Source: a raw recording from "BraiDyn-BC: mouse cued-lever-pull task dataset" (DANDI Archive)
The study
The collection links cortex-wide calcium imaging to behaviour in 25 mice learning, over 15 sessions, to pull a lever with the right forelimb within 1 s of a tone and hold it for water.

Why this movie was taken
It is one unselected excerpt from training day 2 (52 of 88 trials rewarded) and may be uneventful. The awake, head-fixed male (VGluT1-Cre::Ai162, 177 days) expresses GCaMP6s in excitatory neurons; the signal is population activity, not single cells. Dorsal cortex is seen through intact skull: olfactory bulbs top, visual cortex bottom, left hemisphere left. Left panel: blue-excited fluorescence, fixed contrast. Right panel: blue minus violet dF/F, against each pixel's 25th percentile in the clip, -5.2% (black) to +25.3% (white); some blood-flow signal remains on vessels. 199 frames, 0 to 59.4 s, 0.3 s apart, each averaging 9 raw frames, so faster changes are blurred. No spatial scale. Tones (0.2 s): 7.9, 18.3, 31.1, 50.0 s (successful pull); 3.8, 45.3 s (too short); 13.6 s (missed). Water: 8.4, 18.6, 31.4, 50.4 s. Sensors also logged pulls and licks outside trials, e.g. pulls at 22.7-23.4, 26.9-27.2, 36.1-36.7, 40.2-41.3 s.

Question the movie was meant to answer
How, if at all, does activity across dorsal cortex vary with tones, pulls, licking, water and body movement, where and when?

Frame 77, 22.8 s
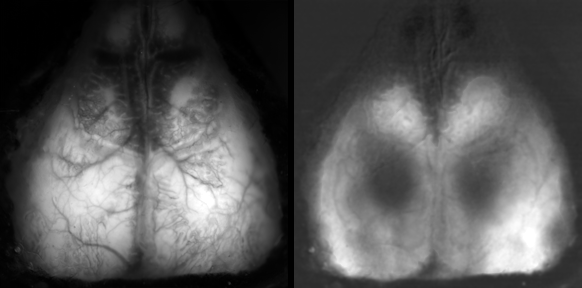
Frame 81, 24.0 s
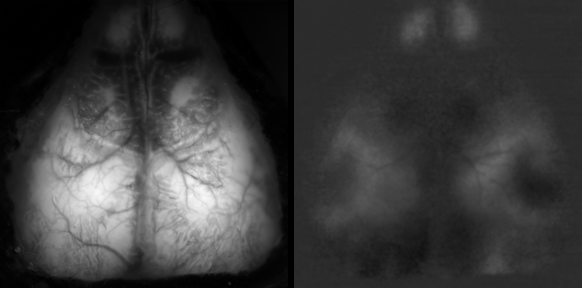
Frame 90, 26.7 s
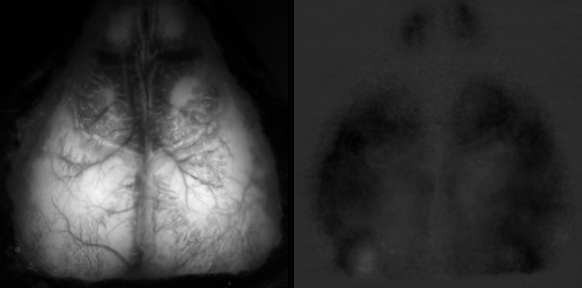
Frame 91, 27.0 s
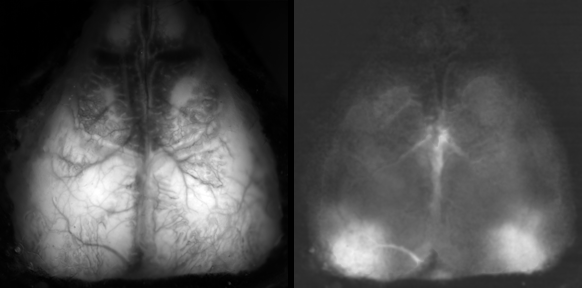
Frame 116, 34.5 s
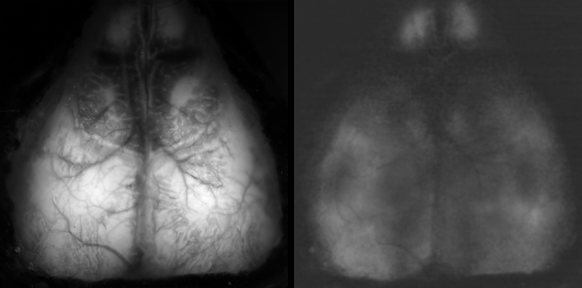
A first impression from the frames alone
Three sharp bursts share one map: frontal and visual cortex surge, limb-trunk cortex stays out and the olfactory bulbs are low. Seen: at 22.8, 49.2 and 54.3 s the same sharply bounded oval in each hemisphere stays near baseline or rises least while its surroundings surge in a single 0.3 s step, with the bulbs low each time. Two bursts accompany a pull and one has no logged action. The strongest visual side differs: right at 22.8 s, left at 49.2 and 54.3 s. Inference: this may be a discrete brain state, with limb cortex lacking input or locally inhibited and breathing or sniffing low, in which a pull can occur but is not required. It differs from rewarded trials, where limb-trunk cortex becomes dominant.

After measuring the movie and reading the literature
Brief cortex-wide bursts that largely bypass limb-trunk cortex
Three times in one minute most of the mouse's upper brain surface lit up for about half a second while a patch that follows body movement gained far less, and the same mouse at rest showed at least two similar bursts, both near a lever movement.

What could not be tested comes first: there was no face, whisker or pupil trace, field potential or full-rate movie, and load came as 2 s means. Cause is therefore inferred.

The bursts are real in 3 of 3 named events. At 22.8, 49.2 and 54.3 s frontal, lateral and visual cortex gain 9-21.5 points of dF/F in one 0.3 s frame, while the paired ovals gain 3.3-3.9. The hole is present in blue light before violet subtraction. ROI surrogates never gave three such bursts (0 of 2,000; 0.14 expected), but I set that criterion after seeing them. 'One map' is too strong: onset maps correlate at 0.38-0.72 and whole-map matches are no commoner than in surrogates in any movie tested. Visual cortex rose earlier in 2 of 3.

The full pattern recurs in 1 of 5 other movies, the same mouse at rest: 4 events against 1.26 expected (p 0.027), only 2 with strong sparing (41.4, 47.1 s). Another mouse shows a weaker form without visual cortex, with ovals gaining 6-7 points; a third is not above chance (p 0.07); a fourth and the anaesthetised clip show none.

The oval follows body load in 5 of 5 awake clips (rho 0.67-0.90), more tightly than frontal cortex, though lateral cortex nearly equals it in one (0.88 against 0.90). My reading is that a brief arousal, facial event or twitch activates much of cortex while limb-trunk cortex lacks its usual input. Against it, load at 22.8 s was average (1.0); it was 0.2 and 0.6 at the others. Looser events coincide with lever onset in 8 of 10 at rest and 5 of 5 in another mouse, but in 2 of 5 here (p 0.35) and 0 of 20 in a mouse with one logged pull; most pulls in the main clip lack the pattern.

Local inhibition is not shown, since ovals rise at each onset. Bulbs are low here and in 5 of 5 events in one other mouse, but not in this mouse at rest. Residual motion gives no firm sign of a hidden jerk.

Nine-frame averaging may make sequential activity look simultaneous, and scatter blurs the oval, but neither would create a bilateral hole. Interictal-like events remain the main rival; the authors report none.

The nearest opened paper shows limb cortex separating moving from resting mice. What is left as new is limb-sparing bursts in one mouse. Full-rate imaging aligned with the dataset's face, pupil and paw video would decide.

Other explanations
(1) Interictal-like aberrant events known in some GCaMP6 lines, about 18%. For: brief, >10% dF/F, bilateral, seen at rest. Against: the authors report no such activity in their animals; published events were largest anterolaterally and usually lower in visual cortex, here visual is often strongest; shape varies; 3 in 60 s is 0.05 Hz against 0.1-0.5 Hz. Untested: no field potential, and 0.3 s averaging hides true width.
(2) Chance overlap of ordinary fluctuations, about 12%. For: no whole-map excess in any movie tested; onset maps as low as r 0.38. Against: ROI surrogates 0 of 2,000, with a post hoc criterion.
(3) Active inhibition of limb cortex, about 7%. For: ovals dip before 49.2 s. Against: the dip precedes the burst, and ovals rise at 3 of 3 onsets (+3.3 to +3.9). Only excitatory cells are imaged.
(4) Artefact of motion, subtraction, blood flow, projection or averaging, about 5%. The wide-field projection sums depth and scatter, which can soften the oval edge and add to its gain but would not create a bilateral hole. Averaging 9 frames can make a sequence look simultaneous and can stretch or merge a brief event. The clip's percentile baseline sets zero, not the one-frame gains' spatial pattern, beyond scaling. Saturation at frame 165 only understates visual cortex. The hole is present in blue alone. A 60 s excerpt cannot give a session rate.

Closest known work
Nearest opened: PMC10986998 (passages). Forelimb and hindlimb somatosensory cortex contribute most to telling moving from resting mice. Same: limb cortex tracks body movement. Left as new: brief bursts of other cortex with limb-trunk cortex gaining little, seen in one mouse.
PMC5604087 (passages): brief, large, bilateral epileptiform events in some GCaMP6 lines. Same: size, brevity, symmetry. Differs: anterolateral maximum, rate, genotypes; no Ai162 entry returned.
PMC12871110 (passages): recurrent resting motifs including localised retrosplenial and visual bursts; no limb-sparing burst in the passages read.
PMC9671502 (passages): lever pulls and spontaneous limb movements decoded from preceding activity; this map not described in the passages read.
PMC13326863 (abstract only): whisking events co-occur with whole-body twitches and pupil dilation; auditory cortex only.
PMC11209646 (abstract only): arousal relates to global and regional cortical voltage.

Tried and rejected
Whole-map template matching as evidence of a discrete state: no excess in main, other2, other4, other5 or other6 (other3 not tested).
Low bulbs as a signature: present in other2 (5 of 5) but not in other6; bulb and oval signals are correlated in main (r 0.56), so they may mark quiet periods.
Residual motion as evidence of an unlogged jerk at 49.2 s: a midline strip peaks there (0.23 px) but the whole-area fit does not, so I do not rely on it.
Lever coupling in main: 2 of 5, p 0.35.
First motion/surrogate script returned nothing; redone as checks.
Searches 24 and 25 gave no match by abstract.
Not run: load at limb-sparing against limb-including bursts; sensitivity of counts to ROI placement and thresholds.

